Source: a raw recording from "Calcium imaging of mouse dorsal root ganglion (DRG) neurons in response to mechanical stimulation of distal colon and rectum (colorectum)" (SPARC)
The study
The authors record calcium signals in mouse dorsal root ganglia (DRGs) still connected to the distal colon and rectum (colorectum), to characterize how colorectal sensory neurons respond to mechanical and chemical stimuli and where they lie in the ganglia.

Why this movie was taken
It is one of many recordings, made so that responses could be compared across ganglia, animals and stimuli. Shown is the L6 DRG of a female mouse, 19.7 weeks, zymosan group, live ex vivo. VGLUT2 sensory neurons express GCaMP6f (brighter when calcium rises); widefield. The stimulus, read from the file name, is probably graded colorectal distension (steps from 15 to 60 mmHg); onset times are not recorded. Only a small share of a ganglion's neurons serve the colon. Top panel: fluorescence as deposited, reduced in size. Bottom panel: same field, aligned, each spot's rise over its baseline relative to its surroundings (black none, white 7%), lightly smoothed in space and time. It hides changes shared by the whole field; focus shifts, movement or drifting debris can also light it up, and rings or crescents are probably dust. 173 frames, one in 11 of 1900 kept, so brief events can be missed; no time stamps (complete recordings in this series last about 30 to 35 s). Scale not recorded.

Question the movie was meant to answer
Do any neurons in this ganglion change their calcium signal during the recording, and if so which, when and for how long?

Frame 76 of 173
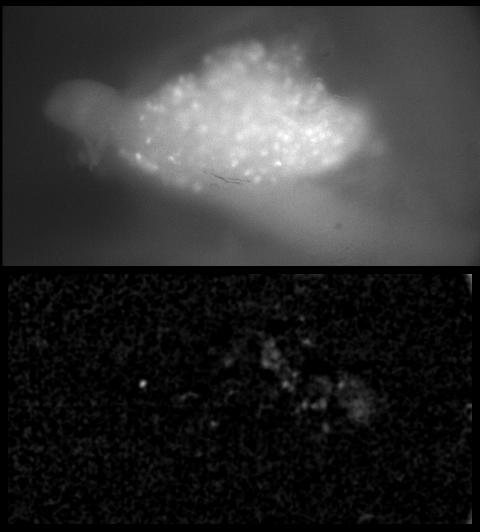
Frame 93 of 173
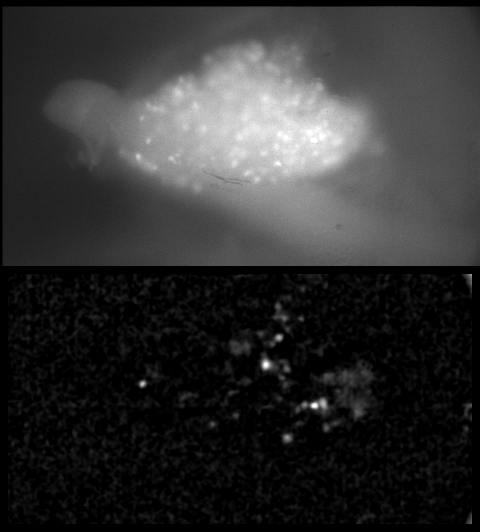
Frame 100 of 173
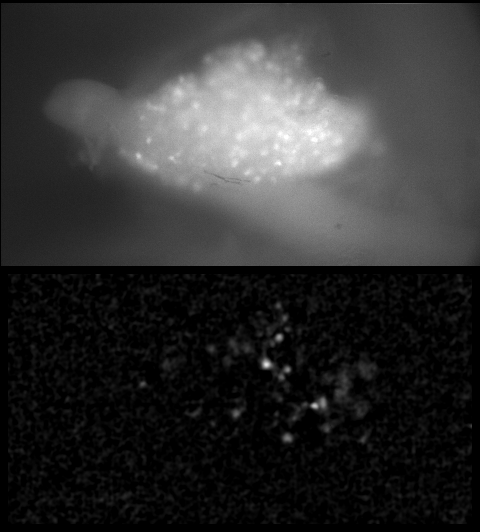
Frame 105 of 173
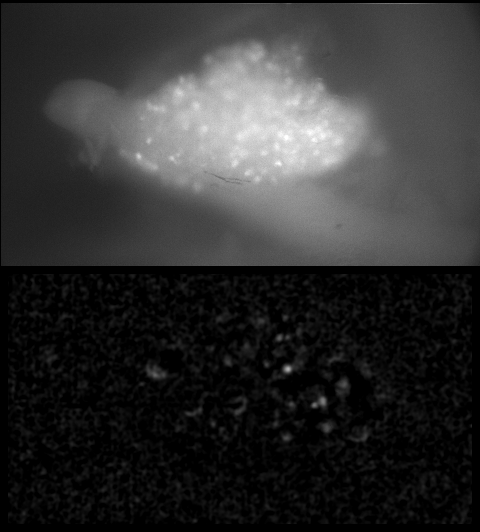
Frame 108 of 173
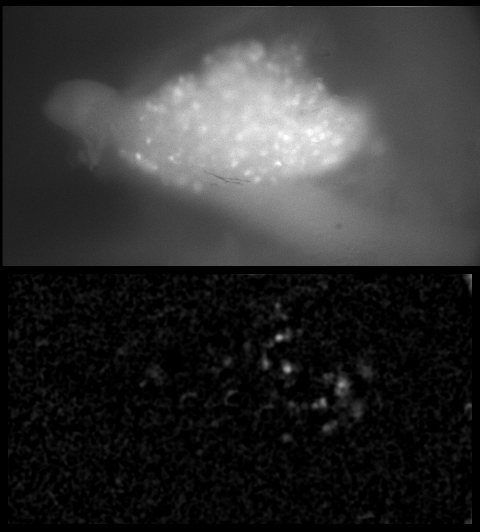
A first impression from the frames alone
Recruitment order reverses between the second and third steps. In step 2 the tapered pair is already the strongest signal at frame 79, while the lobe-base soma is only faint at frame 84 and distinct by frame 89, more than 10 frames after onset (roughly 2 to 3 s if the recording has the usual length). In step 3 the lobe-base soma is already prominent at frames 108 to 109, within a couple of frames of the displacement, and outshines the tapered pair. A latency that shortens this much is larger than axonal conduction would explain. It could mean that a higher pressure crosses threshold sooner, that the wall creeps, or that the first responses sensitized the ending.

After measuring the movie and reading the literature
One colon nerve cell responds faster next step
One colon-stretch-sensitive neuron brightened slowly during the second pressure step but promptly during the third, so its lag behind its neighbours disappeared; the order did not clearly flip, and the brightness comparison is spoiled because the neighbour saturated the camera.

Colorectal afferents fire when the gut wall is stretched, and GCaMP6f in the soma sums that firing. Displacement of the ganglion shows four steps, fitting the published 5-s distensions at 15, 30, 45 and 60 mmHg; steps 2 and 3 are then nominally 30 and 45 mmHg (inference).

The tests that would settle the cause, full-rate onsets and identical logged pressures, cannot be run here. The test of the reversal could be run and came out against it: of three partner cells, two rise together with the lobe-base soma in step 3 within error, and only one, partly clipped, trails it by about one frame. The impression of overtaking comes largely from the camera. The brighter pair member sits at the 8-bit ceiling in step 2 and again from step 3, enters step 3 with raised calcium and adds little.

What is seen is narrower. One soma reaches half its rise after 13 frames in step 2 and after 3 in step 3, with equal amplitude, in 9 of 9 measurement choices: about 2.5 s against 0.6 s. Mostly a slow climb becomes a fast one; onset moves by about 3.5 frames.

Could processing have made this? I measured the deposited panel, not the smoothed difference panel, which saturates for this cell. Keeping one frame in 11 blurs onsets by about 0.2 s, far less than the change. Widefield light from deeper tissue mixes in; surround correction and unclipped values (maximum about 181) make that an unlikely cause.

Do other cells do the same? In this movie 14 of 18 unclipped sites were slower at their first responding step than at the next, against 49% expected from noise, but 6 of 9 at a strict cutoff. In a second recording the counts were 14 of 18, 13 of 21 or 7 of 8 depending on cutoff, and in a saline ganglion 6 of 6 or 1 of 2. This is a tendency, sensitive to selection, and part of it may be faster filling.

The likely, untested, cause for this soma is sparse firing near threshold, which the laboratory has described in words (PMC6513768). Pressure alone does not suffice: in the second recording the same soma responds already at step 1 and promptly at step 2. Only 2 of 13 matched sites gain a step-1 response like this and at least one loses it; recording order and pressure are unknown.

New here is a single measured example; the passages read report no rise times across steps.

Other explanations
1. Faster stimulus delivery in later steps: likely a small part, unlikely the whole (under 10%). Ganglion brightness half-rise goes 3.9 to 2.7 frames from step 2 to 3, about 1 frame against A's 10; C and D were prompt in step 2 while A was not. It could explain much of the small speed-up of many other sites.
2. History: sensitization or wall preconditioning/creep, about 35% as an important contributor. For: A's threshold differs between two recordings. Against: only 2 of 13 matched sites (A and 340,119) go from no clear step-1 response here to a clear one in Lyr2, and at least one (307,75) goes the other way; recording order and true pressure are not recorded, and Lyr2 tissue also moves faster at step 2 (2.7 vs 3.9).
3. Residual calcium: explains A's visibility at frames 106-108 (already +3%), not the shorter half-rise above its own pre-step level.
4. Camera clipping and panel saturation: about 90% a main cause of the reversed brightness ranking; not of A's speeding, since A peaks at about 181 of 255.
5. Movement or focus: about 5% for A; compact signal, stable to ROI choice, ramp continues after displacement settles.

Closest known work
Nearest: PMC6513768 (opened): same lab, preparation and steps; graded-distension GCaMP6f traces in Fig 3B by caption, and the statement that threshold stimuli give only a few spikes over seconds. What is left as new: one soma's measured rise time at two successive steps, and its different threshold in a second recording.
PMC7991386 (opened): same method and threshold classes; no latency analysis in the passages read.
PMC7712199 (passages opened): review of colorectal mechanics; says models have not yet connected wall mechanics to endings.
PMC3380032 (not opened, abstract opening): mouse muscle spindle firing rises with stretch size and ramp speed; different receptor, rate rather than latency.
PMC4416596 could not be opened.

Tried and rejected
Went against the reading: order reversal absent for 2 of 3 partners; the slow-then-fast tendency is not significant at the strict cutoff in this movie (6 of 9) and vanishes in Lyr2 at the loose cutoff (13 of 21, median 5.3 to 4.1, five sites faster by more than 2 frames and five slower). B has t50 10.0 then 10.3 at one pixel and 10.6 then 6.6 one pixel away, so single values are uncertain by a few frames. H stays slow at steps 2 and 3 and fades at step 4. In the saline ganglion, (304,90) is fast from step 1 (by eye).
Rejected as causes of A's speeding: residual calcium, ROI choice, movement.
Unusable: unclipped halo around C (1-2% signal); single-frame >2% onset rule. 20200828 showed no usable steps; the shear movie has no pressure steps.
Cannot be run: full-rate onsets, regression on logged pressure, identical-pressure repeats. Eight literature searches found no paper on per-cell latency across colorectal distension steps.

